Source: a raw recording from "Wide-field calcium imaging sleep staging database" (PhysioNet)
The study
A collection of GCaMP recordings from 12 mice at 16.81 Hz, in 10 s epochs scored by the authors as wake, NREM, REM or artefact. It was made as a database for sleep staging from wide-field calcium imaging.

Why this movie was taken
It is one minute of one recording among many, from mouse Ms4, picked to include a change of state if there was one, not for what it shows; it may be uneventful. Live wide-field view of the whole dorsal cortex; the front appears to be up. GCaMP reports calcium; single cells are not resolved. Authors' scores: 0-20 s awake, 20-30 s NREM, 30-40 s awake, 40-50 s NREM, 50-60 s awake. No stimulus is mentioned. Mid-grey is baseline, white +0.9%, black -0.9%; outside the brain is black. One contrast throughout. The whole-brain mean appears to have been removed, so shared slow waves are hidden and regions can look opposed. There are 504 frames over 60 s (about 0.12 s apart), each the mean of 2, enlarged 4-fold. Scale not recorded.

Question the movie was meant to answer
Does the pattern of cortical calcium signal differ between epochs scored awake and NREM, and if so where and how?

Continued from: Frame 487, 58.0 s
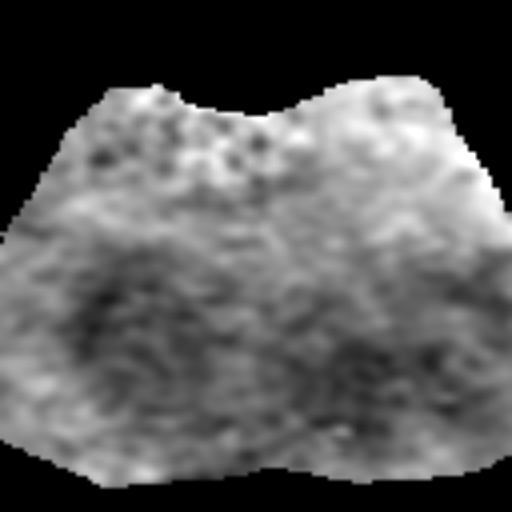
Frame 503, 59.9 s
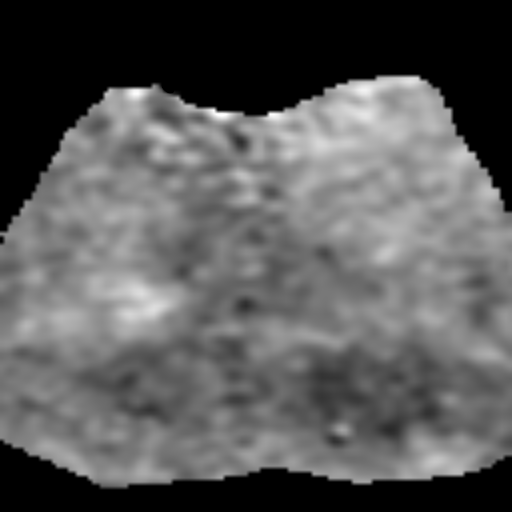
Activity passes backward from frontal-motor into somatosensory cortex in both hemispheres, ending the central part of the lull, while visual cortex stays quiet. GCaMP signal remains high in front until about 58.8 s; paired sensorimotor bands rise behind it by 58.9 s, and within another 0.2 s raised signal reaches somatosensory-parietal cortex on both sides as frontal signal falls by about half. It then holds there to 59.9 s, strongest in the hemisphere opposite the frontal leader. Corticocortical spread or staggered thalamic drive could produce this order; it is scored awake, so backward recruitment is not specific to NREM.

The midline turns low along much of its length at 59.3 s, consistent with hidden shared activity, although shifting frontal spots suggest vessel movement too.

Across the minute, bilateral bursts and lulls occur in both scored states. Visual cortex pulsed about twice a second most strongly from 20.5 to 27 s and 34 to 41 s, through NREM and the brief wake between, and almost stopped once wake appeared sustained. That rhythm follows drowsiness better than the scores do, but one minute with its shared signal removed shows no pattern that reliably separates wake from NREM.

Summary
Neurons of the two cortical hemispheres fire in coordinated regional patterns, probably through callosal links and shared thalamic input, and GCaMP reports their pooled calcium. While awake, the cortex began in weak, regional activity (0.0 s), broken by a brief one-sided frontal burst (about 2 s) and a bilateral medial parietal burst (3.3 s). From 13.7 s, still scored awake, matching somatosensory-parietal areas alternated between lulls and bursts, at 16.2, 22.2, 26.1, 29.3, 35.5, 39.2, 47.5 and 51.4 s. Visual cortex added faster pulses about half a second apart: one-sided and scattered from 9.2 s, bilateral and strongest at 22.3-25.6 s and 34.5-40.9 s, then fading. Neither the slow cycle nor the pulses switched at the scoring boundaries of 20, 30 and 40 s. Near 48.5 s the brain appeared to shift abruptly and the visual pulses all but ceased, suggesting arousal before wake scoring at 50 s. Frontal-motor cortex was then active (53.6, 58.0 s) and activity passed back to somatosensory-parietal cortex (59.1 s). Arousal itself was not measured, and blood or movement probably contributes to some of the signal.

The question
The movie answers only partly, and shows no pattern that reliably separates the states. Parietal bursts do not: those at 16.2 s (awake) and 47.5 s (NREM) match closely (pattern correlation 0.88), with the same stronger hemisphere, and another came at 51.4 s after wake scoring. The best candidate is the visual rhythm (1.2-2.8 Hz). In one hemisphere its size by epoch was 0.08, 0.10, 0.11 (NREM), 0.13, 0.08 (NREM) and 0.02%, so it runs through NREM and the brief wake between and nearly vanishes only in the last wake epoch. Two other minutes from this mouse show a similar patch, weaker as wake is sustained; two other mice do not show it clearly. Frontal activity looks commoner in wake (53.6, 58.0 s) but also occurred in NREM (42.5 s). Removing the whole-brain mean may hide the main NREM feature, shared slow waves, and only two 10 s NREM epochs were seen.

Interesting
1. Visual cortex pulses about twice a second, well matched between hemispheres (25.2-25.6 s; 38.9-40.6 s), and almost stops after 48.5 s. It could be a local delta rhythm of drowsiness and light sleep that ends on arousal. The pulses are clear; their cause is uncertain, since breathing-related movement was not measured. EEG over visual cortex with EMG, pupil and breathing would separate these.

2. The anterior midline is often low during bursts and high during lulls (16.2, 17.2, 47.6 s), as a sinus without neurons would look if shared activity had been subtracted. Confidence is moderate: 40.1 s is an exception, movement shifts its spots, and regression of the mean would weaken the argument. Restoring the mean and comparing it with the strip would test this.

3. Recruitment routes vary: visual before parietal at 25.6-26.1 s, backward from frontal cortex at 58.9-59.1 s, in place at 47.5 s, while quieting ran back to front at 30.5 s. Cortical excitability may select the route, but staggered regional firing could mimic spread. Confidence is low. Flow analysis across many epochs, then silencing frontal cortex or thalamus, could test it.

